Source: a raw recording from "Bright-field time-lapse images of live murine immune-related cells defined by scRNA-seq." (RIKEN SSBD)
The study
The depositors filmed single live mouse cells in bright field, then isolated each with an automated cell picker and profiled it by single-cell RNA sequencing, which gave its type. One set covers three cell lines (T cell, leukemia, hematopoietic progenitor); the other covers primary peripheral blood mononuclear cells (CD4+ T, CD8+ T and B cells).

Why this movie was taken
It is one of many recordings pairing a cell's live appearance with its sequenced type, and was not chosen for any event. It follows one primary CD4+ T cell. Greyscale transmitted light, Nikon Ti2-E inverted microscope, 20x objective, one focal plane; there is no reporter, and brightness is optical contrast that depends on focus. 30 frames, 1 min apart, 0 to 29 min. The field is a 32 x 32 µm crop, enlarged 4x (bicubic) to 0.08 µm per pixel, so the enlargement adds no real detail; contrast is fixed and no frames were dropped or averaged. The crop appears to be re-centred on the cell in each frame (inferred), so travel across the dish cannot be read. No treatment or control is recorded; medium, temperature and substrate are unknown.

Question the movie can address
What do the cell's outline, size and internal bright-field texture look like over 29 min, and do they change?

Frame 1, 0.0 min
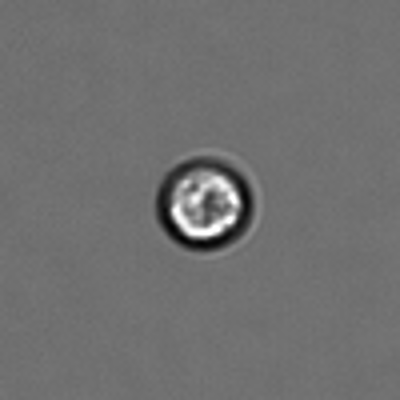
This is a single CD4+ T cell from mouse blood, typed afterwards by its own RNA. Resting CD4+ T cells are generally small, with a compact, heterochromatin-rich nucleus filling most of the volume and a thin shell of cytoplasm holding a few mitochondria. Beneath the membrane, an actin cortex tethered by ERM proteins and tensioned by myosin II keeps a circulating cell round. Chemokine or integrin signals can break that symmetry within minutes, producing a leading edge and a trailing uropod, and antigen-receptor signalling can drive spreading. The recording asks whether this cell's outline, size or interior changes over half an hour with no recorded stimulus.

At the start the cell is rounded and unpolarised: its outline is nearly circular, about 7.5–8 µm across including the dark refractive edge, with no visible lamellipodium, uropod or bleb. That size fits a resting lymphocyte better than an enlarged blast. The smooth edge and strong refraction suggest an intact, unspread cell, though they cannot establish viability or activation state. The mottled interior probably combines condensed chromatin with overlying organelles, but one unlabelled focal plane cannot separate them, and the cell's lens-like refraction and focus also shape the bright inner rim.

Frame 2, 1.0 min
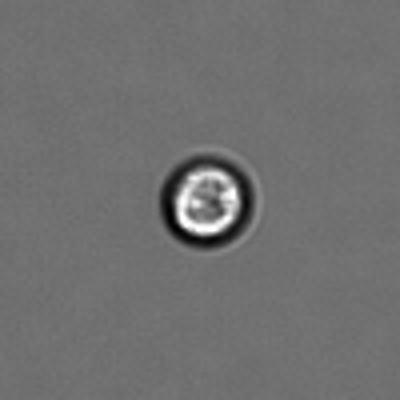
The T cell keeps its round, unpolarised shape while the pattern inside it is reworked within a minute. Its outline stays nearly circular and its diameter is unchanged within measurement error, with no protrusion or flattening, so the cortex shows no sign of yielding to a leading edge or to spreading.

Inside, the small dark spot near the margin and the dark central patch seen at the start can no longer be matched one to one. The mottled centre is now enclosed by a more continuous bright rim, with bright patches on opposite sides. Mitochondria and vesicles can shift over a minute, but a change this widespread under a constant outline probably owes more to the whole cell tumbling, as a loosely attached sphere could, presenting its nucleus and organelles from another side. A small change in focus could also strengthen the rim. One interval cannot separate these, and it gives no evidence of chromatin remodelling or activation.

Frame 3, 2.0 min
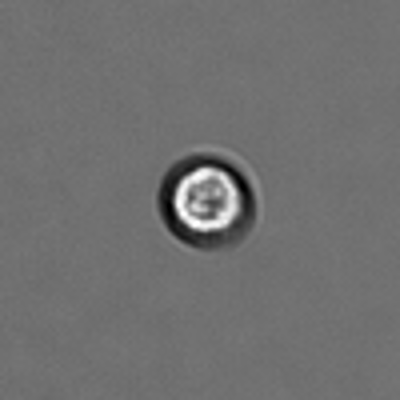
The T cell loses some of its radial symmetry. On one side its refractive margin becomes broader and paler, with a slight bulge in the outline, while the bright inner ring sits off-centre toward the opposite side. The cell is at most a few percent wider, too little to call swelling or spreading.

A softer margin on one side suggests a gentler slope or thinner cytoplasm there. The cortex may be yielding locally, letting cytoplasm bulge out as an early, shallow protrusion or a broad bleb, perhaps with the nucleus lying eccentrically. Alternatively, a slightly non-spherical cell may have rolled or tilted; the mottled interior has again rearranged, which fits the tumbling suggested earlier. A uniform focus shift alone would not readily produce such a one-sided change. No distinct lamellipodium or uropod is visible, so this is asymmetry, not established polarity; whether the bulge persists on the same side will help decide.

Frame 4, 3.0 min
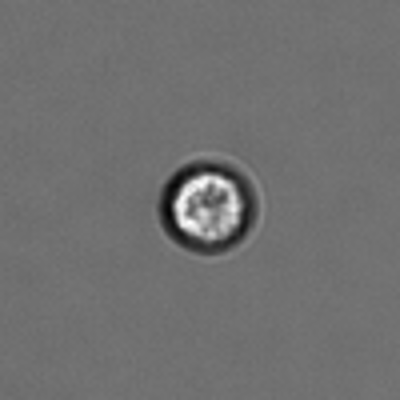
The T cell returns to a nearly circular outline. The shallow bulge and its pale margin are gone, the refractive edge is more even all round (still slightly softer on one flank), and the diameter stays near 8 µm. The asymmetry therefore did not grow into a leading edge, which weakens the idea of an early protrusion.

A small bleb remains possible: in other cells, actin and myosin II reassemble beneath bleb membrane and can pull it back within a minute or two. Rolling could equally turn a slight bump out of profile, and sampling once a minute cannot tell the two apart.

The interior has changed again, with dark patches clustered in one half, the other half paler and speckled, and the bright rim more broken. Continued tumbling would explain a new view of nucleus and organelles without a change in cell size, though organelle movement or a slight shift in the cell's height could contribute.

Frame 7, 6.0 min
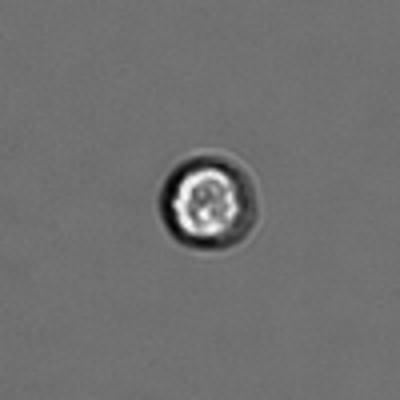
The T cell becomes lopsided again, and this time the asymmetry lasts at least a minute. After being nearly even all round at 4 min, its margin is broad and pale on one flank by 5 min. At 6 min that flank is still pale, with a blunt corner in the outline, and the bright inner ring is narrower and displaced to the opposite side. Overall width is about the same, so the cell is redistributing or re-presenting its contents, not measurably spreading or swelling.

This is the flank that stayed slightly softer at 3 min, so free tumbling alone, which should carry such a feature to other positions, is a less complete explanation. The cortex may be yielding repeatedly at one site, letting cytoplasm collect beside an eccentric nucleus; rocking of a loosely held, uneven cell could look similar. The interior mottling keeps changing while the pale flank stays put, which suggests organelle movement or rotation about an axis through that flank. Neither a lamellipodium nor a uropod is evident, so stable polarity remains unproven.

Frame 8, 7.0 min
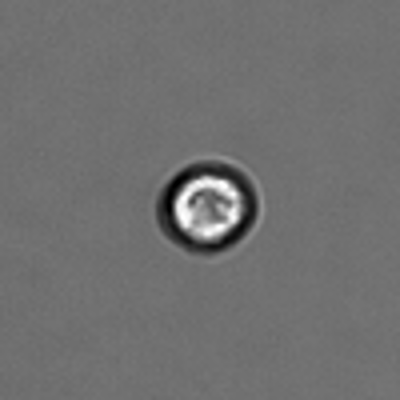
The T cell loses the asymmetry it had held for about two minutes, and a weaker one appears on the opposite side. The formerly pale flank now has a compact, dark refractive edge. The opposite margin has become slightly broader and paler, and a shallow shoulder breaks the curve of the outline beside it. The cell is now marginally wider than it is tall, but its overall size is about the same, so neither swelling nor spreading is evident.

This weakens my suggestion at 6 min that the cortex yields repeatedly at one site; an uneven cell turning over, carrying its thin side around, now fits better. The interior agrees: the bright spot and mottling are replaced by a dark arch with branches inside a thicker, more continuous rim, probably a new view of the nucleus and organelles. Retraction of one broad bleb and growth of another within the minute remains possible. Either way, the cell has not kept a stable front–rear axis.

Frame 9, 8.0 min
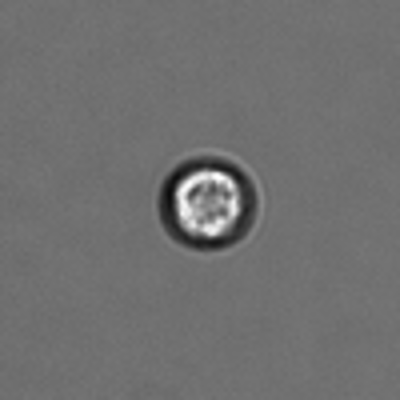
The T cell rounds up again, but its margin softens on more than one side. The shoulder seen at 7 min is gone and the outline is close to circular, about 8.0 by 7.7 µm, so this bump, like the earlier one, did not become a protrusion. The margin that paled at 7 min has not recovered, however; it stays greyish, while the flank that was pale at 5–6 min becomes softer and slightly broader again.

That return tempers my 7 min preference for the cell turning right over, since one thin side carried round should not leave both flanks soft. A slight tilt, or a cortex that yields intermittently at more than one place, would fit better; a small change in height could also weaken the whole edge.

The interior also looks less completely replaced than before. The dark arch has broken into separate patches around a paler centre, but much of the pattern keeps its place, with patches near both arms of the arch. The cell therefore turned little in this minute, and local organelle movement or a small tilt would account for the rest. The cell still shows no spreading or stable polarity.

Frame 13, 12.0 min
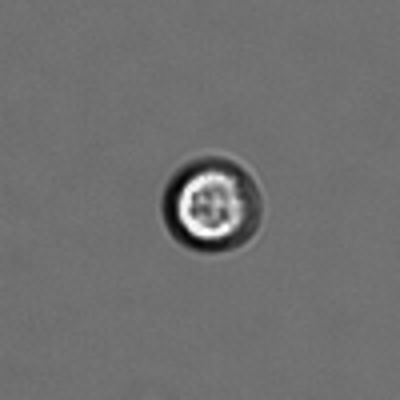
The T cell becomes lopsided again, for two successive minutes, on the flank that was pale at 5–6 min. That side first forms a blunt corner at 9 min, and at 10 min the outline is nearly round with the bright ring notched there and the margin only a little broader. The main change comes between 10 and 11 min, when the margin turns clearly paler and broader, and it stays so at 12 min, while the ring remains thick and even on the opposite side. The cell stays between about 8.0 and 8.3 µm across, so it is neither spreading nor swelling.

Return to the same flank makes free tumbling less likely. The abrupt paling is fast enough for a bleb, which in other cells usually expands within about 30 s and retracts over one to two minutes [PMC4632591]; the corner and notch beforehand suggest the site was already uneven. Equally, an eccentric nucleus may leave a thicker cap of cytoplasm on that side, brought into profile as the loosely held cell rocks. The interior still rearranges every minute, so organelles may be moving, or the cell may be turning about an axis through that flank. No lamellipodium or uropod is visible.

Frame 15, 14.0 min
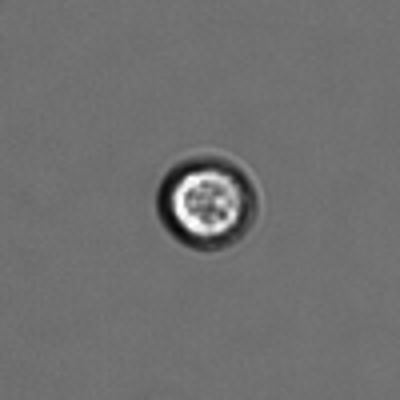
The T cell loses its lopsidedness within a minute, then begins to soften again over a wide arc that includes the old flank. At 13 min the flank that was pale at 11–12 min has a compact, dark edge, the bright ring is nearly centred and the outline is about 7.9 by 7.7 µm. A small blunt corner with a faint pale fleck appears a short way round the circumference. By 14 min the margin from there back to the old flank is broader and greyer, as soft at the old flank as beside it, and the cell is about 8.25 by 7.75 µm.

The soft region is therefore wider than before instead of having moved to a new site. A slight tilt of an uneven cell, or a cortex that firms and then yields again on one side, could look the same. A bright spot inside the ring, toward the old flank, may persist from 13 to 14 min, though dimmer, while the dark mottling around it rearranges. If it is one structure, the cell turned only a little in that minute, and organelle movement or focus must explain some of the changed texture. No leading edge or uropod has formed.

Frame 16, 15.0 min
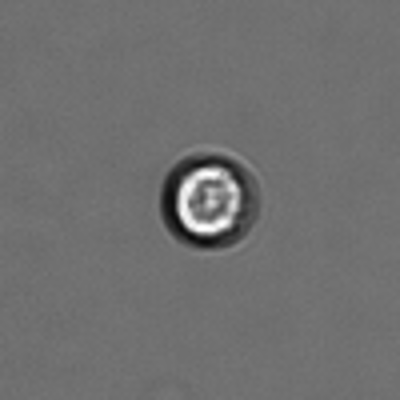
The T cell becomes strongly lopsided again, as the softening that began at 14 min deepens on the flank that was pale at 5–6 and 11–12 min. The dark margin there gives way to a broad, pale crescent, while the margin that held the pale fleck at 14 min is compact and dark. The bright ring is now oval, narrower along the axis toward the pale flank and displaced slightly away from it.

The outer contour stays nearly circular and about 8 µm across, no longer than at 14 min, so the crescent lies largely within the existing outline. That fits a cap of cytoplasm beside an eccentric nucleus, brought into view as the cell rocks, better than a bleb pushing outward, though a shallow, smooth bulge cannot be excluded. Small dark irregularities between ring and crescent may be organelles. The bright spot near that flank is gone and another lies centrally; whether one structure moved is uncertain. This third appearance on one flank suggests a persistent asymmetry in the cell, but slightly uneven transmitted light could also make one side pale more readily. There is still no lamellipodium or uropod to indicate migratory polarity.

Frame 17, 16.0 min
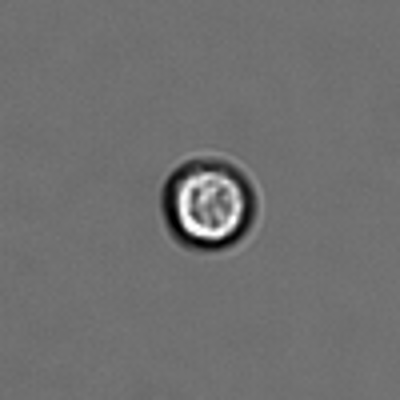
The T cell loses its strong lopsidedness within a minute and rounds up. The broad pale crescent of 15 min is replaced by a compact, dark refractive margin, and the bright ring is rounder and nearly centred. A smaller irregularity, a faint fleck in a slightly uneven margin, now lies about a third of the way round from the former crescent.

The crescent appeared and vanished within two minutes, fast enough for either an uneven cell rocking or a shallow bleb being pulled back by the actomyosin cortex. The cell is a few percent smaller in profile, about 7.8 by 7.5 µm. It shortens by about 0.25 µm along the axis through the former crescent and by about 0.1 µm across it. These changes are near the measurement limit, but their direction slightly favours a bulge being drawn in, or turned out of profile, on that flank. I leaned too far toward rocking at 15 min; a smooth, retracting bulge remains as plausible.

Inside, streaks and dark patches replace the central bright spot, as a new view of nucleus and organelles could produce. The cell still forms no lasting front or uropod.

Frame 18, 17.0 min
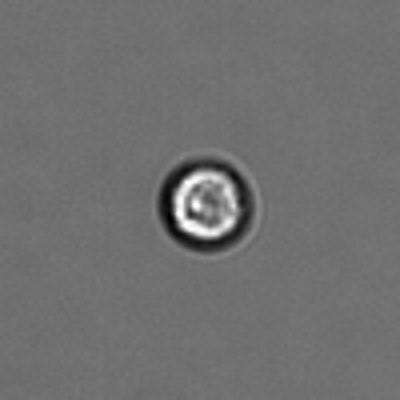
The T cell stays rounded, and the slight narrowing at 16 min does not continue. At about 7.9 by 7.8 µm it is as compact as it was at 1, 4 and 13 min, when its margin was also dark all round, so the 16 min size was the compact end of a repeated fluctuation and not progressive shrinkage. The fleck in the margin has gone and the edge there is compact. A small notch now interrupts the bright ring on the flank that has paled before, beside a slightly greyer margin, but the outer contour does not bulge there. That argues against a sizeable bleb and fits a slight roll or an organelle lying close under the membrane.

Inside, the streaks give way to a bright spot near the side opposite the notch, though a dark patch beside it lies close to where one sat at 16 min. If that patch is the same structure, the cell turned only modestly, and moving organelles or a small height change would have to explain some of the new texture. There is still no spreading or lasting polarity.

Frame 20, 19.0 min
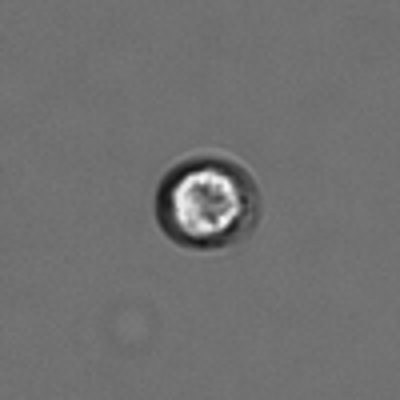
The T cell pushes out, or turns into view, a pale cap of cytoplasm on the flank where the bright ring was notched at 17 min, the same flank that paled at 5–6, 11–12 and 15 min. The cap is smooth at 18 min and paler at 19 min, with small dark granules between it and the ring. This time the outline clearly lengthens: the cell goes from about 7.9 by 7.8 µm at 17 min to 8.5 µm along this axis, while narrowing to 7.5 µm across it. Its projected area rises by about 6%.

A bright internal spot stays in nearly the same place from 17 to 18 min while the cap appears, which argues against a large roll and favours local bulging. Probably the cortex weakens there and internal pressure drives cytoplasm outward. The granules may be organelles or membrane folds. By 19 min the spot is lost and the ring is angular and its interior rearranged, so some tilting may contribute. The notch at 17 min, which I read as a slight roll, may have been an early sign of this. Repetition at one flank makes a weak cortical site or a lasting asymmetry more likely, but a front–rear axis would require the cap to persist.

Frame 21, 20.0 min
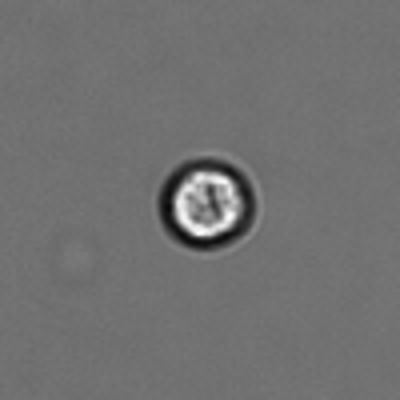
The T cell loses its pale cap within a minute and rounds up, so the bulge of 18–19 min did not become a lasting front. The long axis falls from about 8.5 to 8.0 µm while the other stays near 7.5 µm, and a compact, dark refractive margin replaces the cap and its granules. The bright ring is slightly weaker on that flank, perhaps a trace of the former asymmetry.

If the cap was a bleb, actomyosin rebuilt beneath its membrane probably drew the cytoplasm back. Such a small volume would barely widen the rest of the cell. Tipping the long axis toward the viewer would also shorten the outline, and the new interior, crossed by a dark oblique bar, allows that. The bar may be a nuclear fold, dense chromatin or overlying organelles. My 18–19 min preference for local bulging therefore remains unconfirmed, but the cell again shows reversible deformation without spreading or stable polarity.

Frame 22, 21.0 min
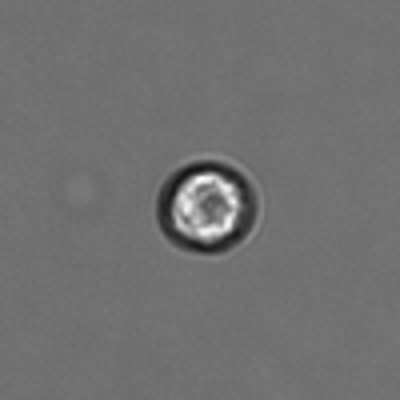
The T cell stays slightly oval, but its softened margin now appears on two opposite flanks instead of one. Its long axis is about 8.1 µm against 8.0 a minute earlier and the other stays near 7.6 µm, no change beyond measurement error. The refractive edge is greyer at both ends of that axis, more so on the flank where the ring was weak at 20 min. A slight tilt of an uneven cell, or mild flattening under an unevenly tensioned cortex, fits this two-sided change better than one bleb.

The bright ring is now scalloped and pointed at one place where the outer contour stays smooth. The oblique bar has given way to a rounded grey patch, off-centre with bright spots beside it. This may be another view of a lobed or indented nucleus, or organelles rearranged around it. The bar's loss within a minute makes a stable nuclear fold seen from a fixed angle unlikely. No front or uropod is visible.

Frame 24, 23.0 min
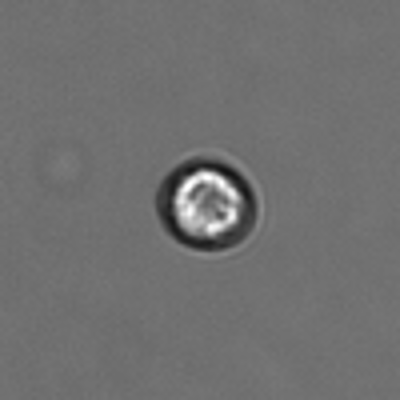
The T cell keeps its margin soft on one flank and adds a second soft patch opposite. At 22 min the margin is broadest and greyest near the flank already paler at 21 min, where the bright ring is broken by dark gaps. By 23 min the opposite flank carries a grey outer cap with a blunt corner, while the first side is still at least as grey, its softest part now slightly further round. The softening has thus spread to both ends of the long axis instead of changing sides. The cell remains about 8.2 by 7.6 µm, so it is not measurably spreading or swelling.

A central grey patch and a bright area beside it stay in roughly the same places from 21 to 23 min, and much of the interior pattern holds with them. The cell therefore probably has not rolled far, and local yielding of the cortex, with cytoplasm shifting around the nucleus, gains support. A small tilt remains possible, since the ring closes partly and a dark spot appears near its former gap. This spot may be an organelle or dense chromatin. With both sides yielding, there is still no lasting front or uropod.

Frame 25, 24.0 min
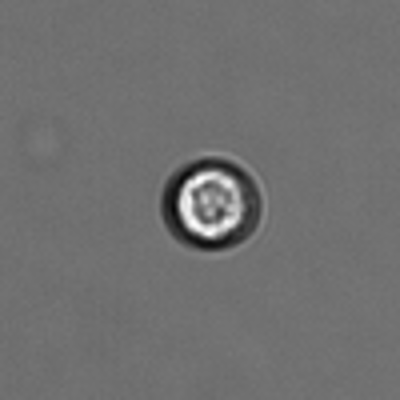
The T cell pulls in, or turns out of profile, the blunt grey cap of 23 min, while the flank that was already soft stays soft. The former cap now has a smooth contour and a more compact, darker margin. The other side keeps the broader, greyer and faintly mottled edge it has had since 22 min, so the cell has gone from softening at both ends back to softening at one. It remains about 8.1 by 7.6 µm, without measurable swelling or spreading.

The dark spot inside the ring may persist, lying about half a micrometre farther from the soft flank. If it is one structure, the cell did not turn far. Modest rocking could carry it inward and hide the corner, while cytoplasm shifting around the nucleus under an uneven cortex could do the same. The rest of the interior no longer matches: the bright ring has closed and thickened, and a cluster of small bright spots replaces the central grey patch I had followed since 21 min; a slight height change may contribute. The cell still establishes no lasting front or uropod.

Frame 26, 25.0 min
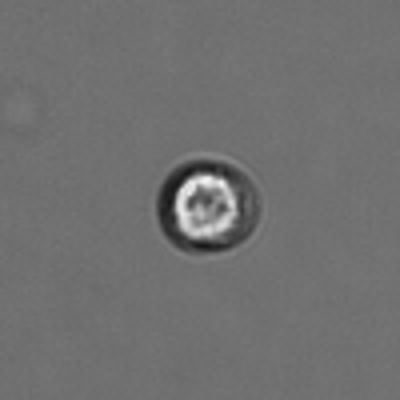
The T cell's soft flank deepens. The edge that was greyer and faintly mottled at 24 min is now a broad, pale cap with thin streaks running roughly parallel to the bright ring, which sits slightly off-centre toward the opposite flank. This is the flank that paled at 5–6, 11–12, 15 and 18–19 min. The long axis is about 8.4 µm against 8.1 a minute earlier and the other axis stays near 7.6 µm, a slight elongation close to the measurement limit, with no sign of general spreading.

The cap probably holds cytoplasm beside an eccentric nucleus, pushed out where the cortex is weaker or turned into profile by rocking. The streaks may be membrane folds or organelles, but fringes from refraction in a thinner region could look the same. A dark spot now lies nearer the cap. If it is the one seen at 24 min, it moved only about half a micrometre, which argues against a large roll, but the rest of the mottling has rearranged so completely that its identity is uncertain. This side has stayed at least partly soft since 21 min without the cell extending a front, so the softness is not yet stable polarity.

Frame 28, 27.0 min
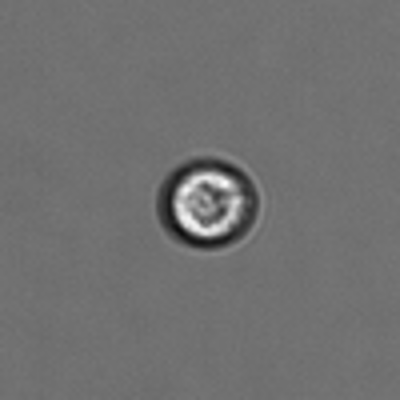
The T cell loses its pale cap over two minutes while staying slightly oval. At 26 min the cap is narrower and darker with fainter streaks, and most of the interior pattern keeps its place, so the cell turned little as the cap began to fade. By 27 min that flank has a darker, more compact margin with only small flecks, and the opposite edge has gained a thin grey band. The outline remains about 8.3 by 7.5 µm, so unlike at 20 min, the fading cap brings little measurable shortening.

This argues against simple retraction of a bleb on that flank. The bright ring instead widens by about 0.4 µm along this axis, taking up most of the narrowing of the cap, and becomes nearly centred. The cell has probably tilted slightly, or its nucleus and cytoplasm have shifted within a fairly steady outline. A bulge forming opposite as the cap retracts could also preserve the length, and a height change may widen the ring.

A notch now interrupts the ring beside the former cap, and by 27 min the inner mottling has rearranged around a grey centre. The softening has not matured into a front or uropod.

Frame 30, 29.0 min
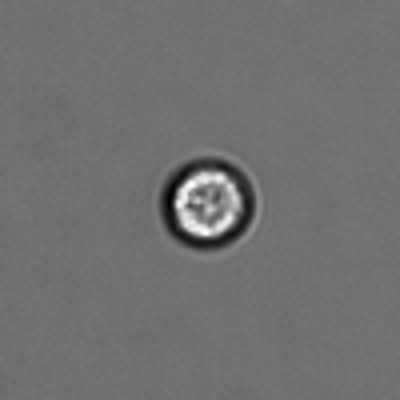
The T cell softens around more of its margin, then rounds up within a minute. At 28 min a grey band runs from one flank, around one side, to the other, while only the remaining arc stays compact and dark and the bright ring is pushed toward it. By 29 min the dark edge is nearly even all round, and the outline has shortened from about 8.2 to 7.8 µm along its long axis while staying near 7.6 µm across.

So wide a soft arc fits poorly with one bleb. Slight flattening under a slackened cortex, then actomyosin pulling the cell back toward a sphere, could explain both the softening and the smaller profile; rocking or a height change remains possible. The interior rearranges again, with separate dark patches around a bright centre.

Over 29 min the cell has repeatedly deformed and rounded, ending near its starting size, with no sustained spreading, front or uropod. That is compatible with a resting cell but does not establish its activation state.

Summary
A circulating CD4+ T cell is generally kept round by a thin actomyosin cortex tethered to its membrane, around a nucleus that fills most of the cell. Polarising signals can break that symmetry, but none was recorded here. This cell began nearly circular, about 7.7–8 µm across, and repeatedly became lopsided and then rounded up. One flank paled at 5–6, 11–12 and 15 min; by 16 min the cell was round. At 18–19 min the same flank formed a pale cap that lengthened the cell to about 8.5 µm, and the cap was gone at 20 min. From 21 min that flank softened again, deepening into a cap at 25–26 min, and the opposite margin joined it at times (21, 23, 27 min); by 28 min the softening reached round much of the edge. At 29 min the cell was round again, about 7.8 by 7.6 µm. Its interior pattern was mostly replaced from minute to minute, but largely held at 3–4, 7–8, 21–23 and 25–26 min. Local cortical yielding with recovery, or rocking of an uneven cell with an eccentric nucleus, could each explain much of this. No lamellipodium, uropod or sustained spreading appeared.

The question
The movie answers this partly. It shows clearly that the cell's outline is near-circular with brief, reversible asymmetry (compare 0, 13, 16, 20 and 29 min with the strongest departures at 15, 19, 25 and 28 min). Projected size shows no lasting trend, but it fluctuates with the margin: when the edge is compact and dark the mean diameter is about 7.7–7.8 µm, and when the flank pales it is usually about 7.9–8.0 µm. Each change is small; the 19 min lengthening is the clearest. Internal texture changes repeatedly, from mottled patches (0 min) to a dark arch (7), streaks (16), an off-centre grey patch (21) and separate dark patches (29). The movie cannot say whether organelles move, the cell turns or its height shifts, nor can it establish volume, viability or activation.

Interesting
1. The same flank paled at 5–6, 11–12, 15, 18–19, 22 and 24–26 min. The T cell may have a lasting asymmetry, such as an eccentric nucleus beside a cytoplasmic cap, or a weak cortical site. Recurrence is fairly certain, its cause is not: another round CD4+ T cell from the same plate kept one side of its margin slightly paler for ten minutes, so uneven transmitted light may favour one side, although it would not by itself explain the coming and going. Nuclear, mitochondrial and centrosome labels imaged in 3D, with the dish turned halfway through, would test it.

2. The cap at 18–19 min lengthened the cell and vanished within a minute. It may be a bleb retracted by actomyosin, since blebs in other cells expand in about 10–30 s and retract over 1–2 min [PMC4632591], though tilting could mimic it; my confidence is low to moderate. Imaging membrane and F-actin every second or two, with and without a myosin II inhibitor, would show whether actin refills a detached membrane before retraction.

3. The interior was mostly replaced each minute while overall size held. Turning in the plane of view does not restore the pattern, so any whole-cell rotation must be largely out of plane. In the minutes when the pattern held (7–8, 21–23, 25–26 min) the margin still changed, which favours local cortical change or organelle movement over a roll at those times; my confidence is low. Tracking surface-bound beads alongside labelled nucleus and mitochondria would separate them, and fixed cells would reveal passive rocking.

